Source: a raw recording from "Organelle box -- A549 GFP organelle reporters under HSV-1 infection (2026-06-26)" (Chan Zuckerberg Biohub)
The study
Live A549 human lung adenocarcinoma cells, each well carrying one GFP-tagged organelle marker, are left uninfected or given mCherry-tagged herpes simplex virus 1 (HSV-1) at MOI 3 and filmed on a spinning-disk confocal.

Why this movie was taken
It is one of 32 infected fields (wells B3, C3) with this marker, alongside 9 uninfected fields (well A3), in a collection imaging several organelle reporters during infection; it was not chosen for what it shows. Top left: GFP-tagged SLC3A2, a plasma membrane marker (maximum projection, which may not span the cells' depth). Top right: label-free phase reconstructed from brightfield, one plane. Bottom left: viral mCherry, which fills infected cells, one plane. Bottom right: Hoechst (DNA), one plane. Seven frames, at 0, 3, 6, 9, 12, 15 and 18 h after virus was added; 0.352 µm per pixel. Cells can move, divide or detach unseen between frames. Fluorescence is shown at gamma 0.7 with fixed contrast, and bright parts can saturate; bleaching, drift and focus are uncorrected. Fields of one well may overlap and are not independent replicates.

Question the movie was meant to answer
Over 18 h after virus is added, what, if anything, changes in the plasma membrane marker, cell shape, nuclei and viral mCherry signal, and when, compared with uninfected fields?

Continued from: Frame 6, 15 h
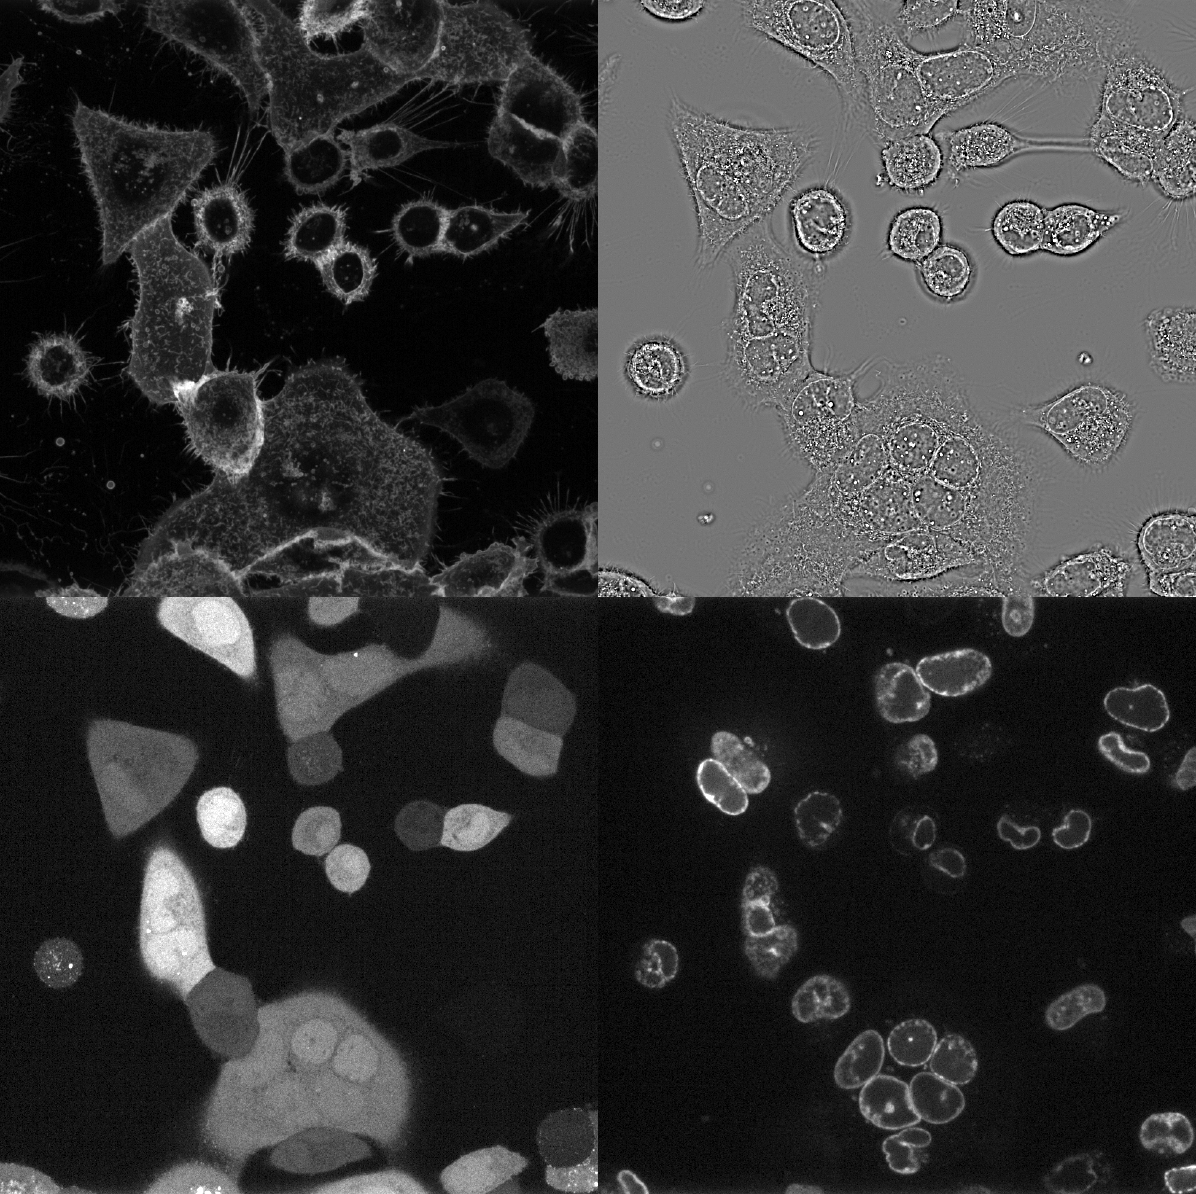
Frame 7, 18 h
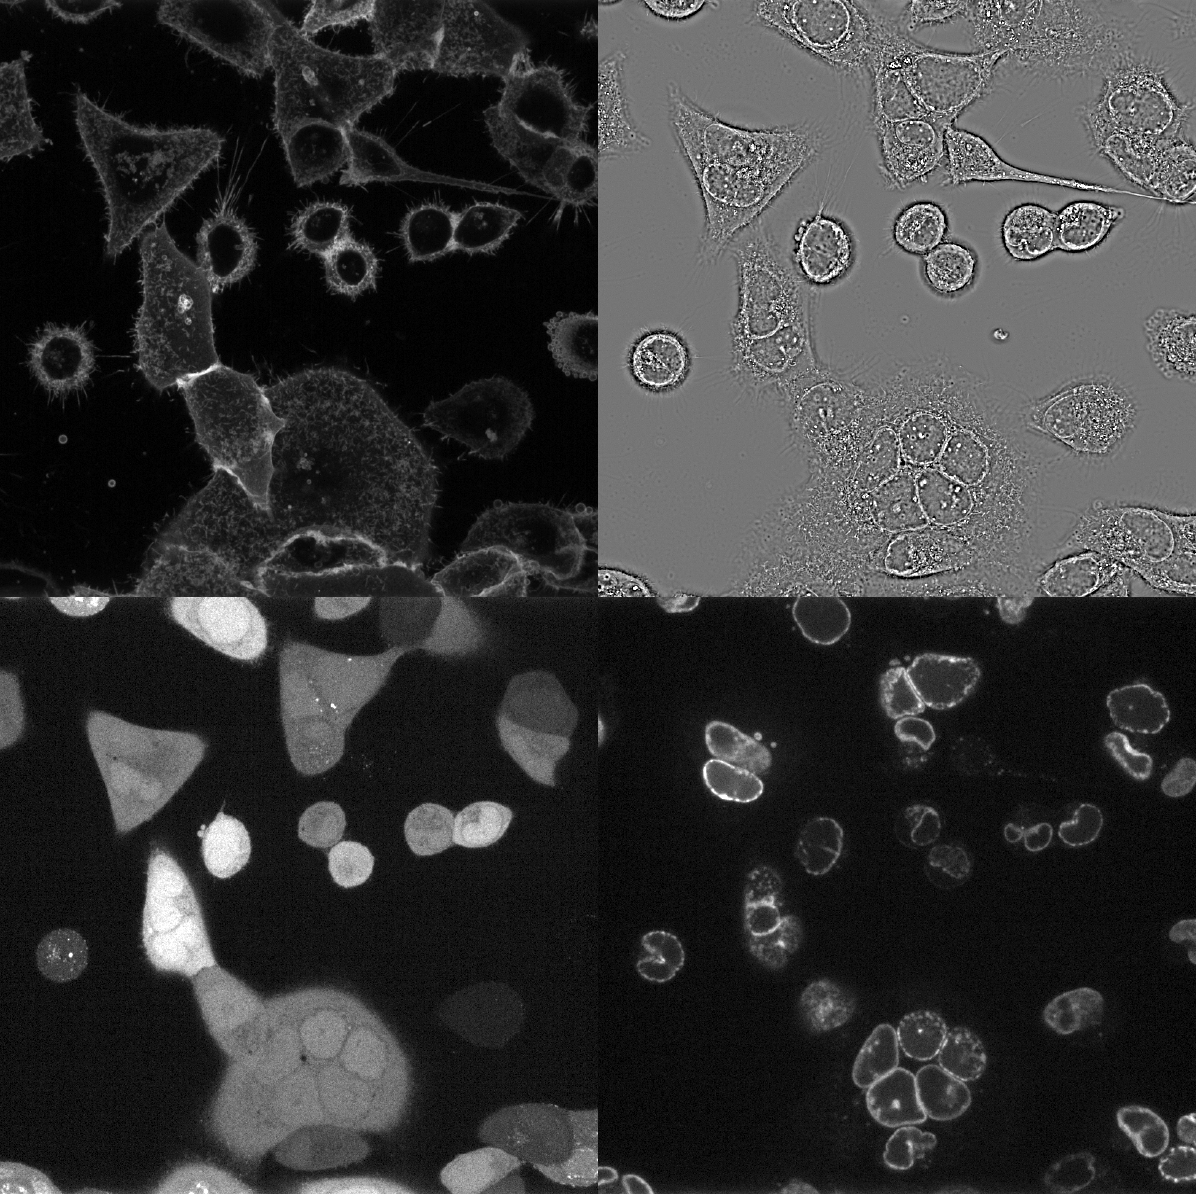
Late infections are catching up. The isolated dim-SLC3A2 cell brightens further, so its long darkness was probably delay. The pear-shaped cell's partner brightens strongly while its nucleus becomes several thin-rimmed lobes, and SLC3A2 still separates the two cells. The tailed cell remains dark as it elongates, but it shows only a Hoechst haze and puncta in this plane. Its nucleus may be out of focus, or it may be a fragment lacking one and so unable to express the virus; its darkness does not show resistance.

The cell under the upper sheet has risen close to the sheet's mCherry and continues its outline, yet it stays about a fifth dimmer inside a round SLC3A2 rim, so it has probably not merged. The large syncytium's neighbour has flattened over it and, clear of the overlap, is now about 40% brighter than the syncytium. The step between them has reversed; a shared cytoplasm should even it out, so independent expression across intact membranes is more likely than fusion.

The syncytium keeps its five nuclei, some with more beaded rims as marginal chromatin probably fragments. The left-hand round cell's nucleus again shows a continuous folded rim, so its speckling at 9 h was probably focus. Small blebs on the brightest rounded cell and an edge cell suggest weakened membrane–cortex attachment, without proving death.

SLC3A2 still coats infected surfaces, but on spread infected cells its typical level is a third to a half below that at 6 to 12 h, whereas uninfected fields show no comparable fall. Uninfected cells meanwhile form a nearly closed sheet with oval nuclei and occasional mitoses, which ties the lasting rounding, retraction and rim-like chromatin to infection.

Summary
HSV-1 converts cells into sites of viral expression and DNA replication, and its surface glycoproteins can also fuse neighbours. At 0 h, SLC3A2 outlined a patchy A549 monolayer with bright contacts, mostly oval nuclei and a few already abnormal cells. By 3 h, contacts had loosened and edges had withdrawn, leaving retraction fibres, before clear mCherry expression. By 6 h, mCherry was faint, many cells were spindles or round, some nuclei were crescents or rings, and about five nuclei shared one SLC3A2 outline, probably through fusion.

mCherry rose strongly by 9 h and kept increasing through 18 h. Meanwhile chromatin formed thin rims, probably around unlabelled replication compartments, and some rims became beaded. More probable fusions appeared at 9 and 12 h, and the central spindle rounded by 12 h. Cells that had been dark brightened at 15 and 18 h; one tailed cell with no clear nucleus stayed dark. SLC3A2 remained at infected surfaces but dimmed from about 12 h, and small blebs appeared at 18 h without proof of death.

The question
Largely answered. Cell shape and contacts change first (3 to 6 h), faint mCherry and remodelled nuclei are clear at 6 h, and strong mCherry follows from 9 h, unevenly between cells. SLC3A2 is redistributed from contacts to retraction fibres, rounded margins and clusters, and on spread infected cells its typical level falls by a third to a half by 18 h. The 0, 6, 9 and 18 h frames show this best.

Three uninfected fields go the other way. Their cells spread from roughly 62–65% to 95–100% of the field, while three infected fields fall from 67–87% to about 45%. Uninfected nuclei stay filled, with none scored as rimmed, some cells divide, and mCherry stays at background. SLC3A2 over cell-covered area changes by −5 to +31% from 6 to 18 h, against −24 to −32% in infected fields. This makes general imaging stress or bleaching an unlikely sole cause, although continued synthesis in uninfected cells could hide bleaching. The comparison rests on one uninfected well, and the inoculum could contribute to the earliest retraction. Three-hour gaps hide exact onsets and the fusion events.

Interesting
1. Probable fusion is early but selective. Five nuclei share an outline at 6 h while mCherry is faint, yet touching infected cells keep SLC3A2 borders at 18 h, and one neighbour goes from dimmer to brighter than the syncytium it overlaps. Fusion may need particular glycoprotein levels or membrane states. Multinucleation is clear; its cause is moderately certain, because some uninfected A549 cells also have two or more nuclei. Mixed cells with two cytosolic dyes, minute-scale imaging and gB- or gD-deficient virus would test it.

2. Nuclei within the large syncytium differ. From 12 to 18 h, two appear brighter in mCherry than the others, and their chromatin rims vary. They may differ in import, leakiness or replication stage, although one optical plane could mislead. Confidence is moderate to low. Z-stacks, ICP8 staining and photobleaching recovery would test this.

3. SLC3A2 gathers in clusters while the surrounding surface dims. Clusters lie over several multinucleate or possibly multilobed cells (large syncytium from 6 h, others by 15 to 18 h). They could be internalised former contacts or surface folds; less replacement or spreading could also dim the surface. In other work, HSV-1 recruits CD98hc to the nuclear membrane, where it may aid capsid exit (PMC8146395), so internal redistribution is plausible, but these clusters are not shown to be nuclear. The dimming is moderately certain and its origin is not. Surface-only antibody labelling, endosome and nuclear-envelope markers, and z-stacks would separate these.

